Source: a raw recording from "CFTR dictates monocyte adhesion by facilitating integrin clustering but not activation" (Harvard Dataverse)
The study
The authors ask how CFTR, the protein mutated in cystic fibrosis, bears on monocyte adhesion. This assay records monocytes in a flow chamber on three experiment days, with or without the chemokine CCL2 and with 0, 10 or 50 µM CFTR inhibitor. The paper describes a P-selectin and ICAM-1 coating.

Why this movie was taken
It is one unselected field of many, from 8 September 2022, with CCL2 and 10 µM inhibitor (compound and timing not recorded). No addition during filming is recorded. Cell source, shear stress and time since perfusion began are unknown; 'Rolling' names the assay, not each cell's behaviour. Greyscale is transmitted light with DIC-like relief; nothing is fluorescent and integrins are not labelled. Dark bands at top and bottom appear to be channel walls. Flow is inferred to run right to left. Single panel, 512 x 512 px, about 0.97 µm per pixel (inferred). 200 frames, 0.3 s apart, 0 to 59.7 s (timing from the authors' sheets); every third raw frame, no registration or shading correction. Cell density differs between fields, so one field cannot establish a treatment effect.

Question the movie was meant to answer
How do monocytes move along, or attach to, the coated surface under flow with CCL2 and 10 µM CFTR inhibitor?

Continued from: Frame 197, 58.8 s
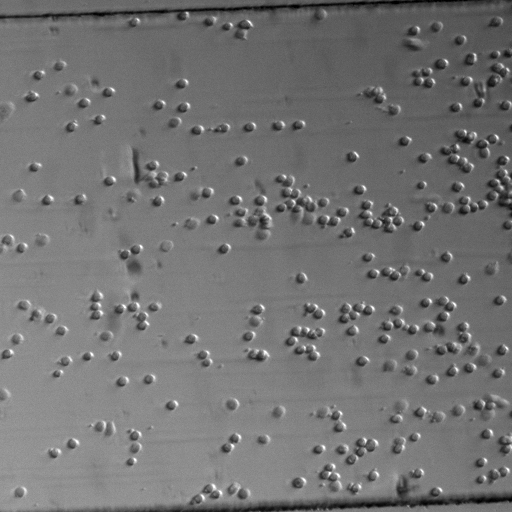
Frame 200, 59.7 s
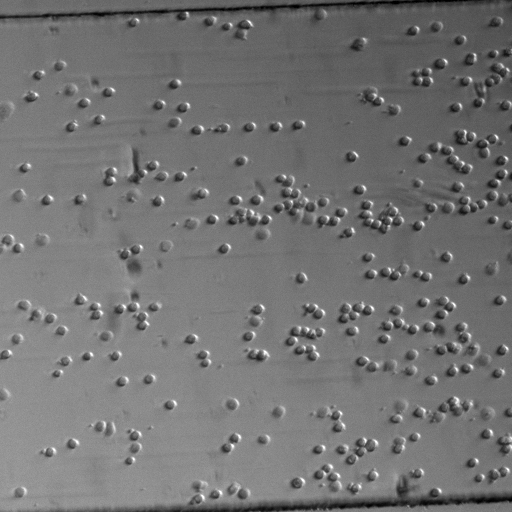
Bound monocytes again outlast the aggregate packed around them. The upstream-edge clump grows and creeps onto the neighbouring chain by 59.4 s, then is largely gone at 59.7 s, leaving streaks just downstream. The chain and several edge cells stay, so the clump's few surface bonds probably failed nearly together under its large drag.

A smaller group farther toward the lower wall instead lodges: it skips about 25 µm by 59.1 s to a pale cell, then slows to roughly 4 µm/s. A newcomer joins a held cell by 59.1 s and remains. Near the upper wall, one or two cells travel alone at about 60 µm/s and look sharper at 59.7 s, perhaps beginning to tether.

One monocyte leaves two holding partners, and lone cells roll at 7 to 11 µm/s, as selectin turnover allows. The film ends with most cells held. None has clearly widened, but two held monocytes have lost about a quarter to a third of their relief since the start, from early flattening or from damage; integrin arrest and any inhibitor effect remain unproven.

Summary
Monocytes reach a surface described as carrying P-selectin and ICAM-1, and their grip ranges from brief tethers to long holds. In other work, selectin bonds support rolling, while chemokine-activated integrins arrest cells on ICAM-1 [PMC3392659]. About 185 cells were already detectable at 0.0 s, and just over half kept the same spots for the whole minute. Others rolled, mostly at about 3 to 15 µm/s, in stop-and-go steps with pauses and skips of 10 to 45 µm (from 4.5 s on). Such steps probably reflect bonds failing together and re-forming.

Held cells slowed travellers and caught passing aggregates (18.0 to 20.7 s, 30.0 to 37.8 s, 54.3 to 57.0 s). Those clumps usually tore loose within seconds, and some shed cells or lodged farther downstream. Capture outpaced these losses: about 245 cells are detectable by the end, especially upstream and in midfield. No held cell clearly widened, but two gradually lost relief.

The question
The movie answers partly. Under these conditions monocytes roll, pause, detach, rebind and hold, alone or beside neighbours. Rolling and re-braking are clear at 4.5, 18.0 and 24.9 s; comparing 0.0 with 59.7 s shows long holds. Cells also changed from rolling to holding on film: about twenty travelled at least 10 µm and then kept their place for 20 s or more. One rolled about 46 µm by 8.7 s and stayed put for the remaining 51 s. That is stronger evidence for firm adhesion than brief pauses, although neighbours may block some cells and integrin involvement is unseen. In same-day fields, 44 to 69% of starting cells held throughout with CCL2 (three fields including this one, 10 or 50 µM inhibitor), against 8 and 13% in two fields without CCL2 (50 µM and none). This fits chemokine-triggered arrest, but density and unknown shear could contribute. No CCL2 field without inhibitor was compared, so the inhibitor's effect cannot be judged.

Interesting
1. One small monocyte, probably the same throughout, slows progressively: about 1.8 µm/s to 18.0 s, then 1.0, 0.5 and 0.3 µm/s over the later intervals. Integrins could be engaging gradually, or selectin bonds accumulating. Confidence is moderate. Tracking many cells with and without β2-integrin block would test this.

2. Capture may be cooperative. By 59.7 s five cells sit in a flow-aligned row where two lay at 0.0 s, and about 55% of newly appearing cells lie within 14 µm of one already there, against 42% for random spots equally far along the channel. L-selectin–PSGL-1 bridges or flow shelter could do this, but cells arriving in crowded lanes or as clumps could too. Blocking L-selectin or PSGL-1 and varying density would separate these.

3. Pale, low-relief cells differ: many stay fixed, while one probably travels about 115 µm over the minute. Two held compact monocytes turn paler on film, one within about 25 s and another mainly after 36 s, with little change in width. So some pale cells may arise from bound compact ones, by flattening or by damage; others may be a distinct leukocyte type. The relief loss is fairly certain, its meaning is not. Viability dye, CD14/CD16 labelling and contact-area imaging would distinguish these.

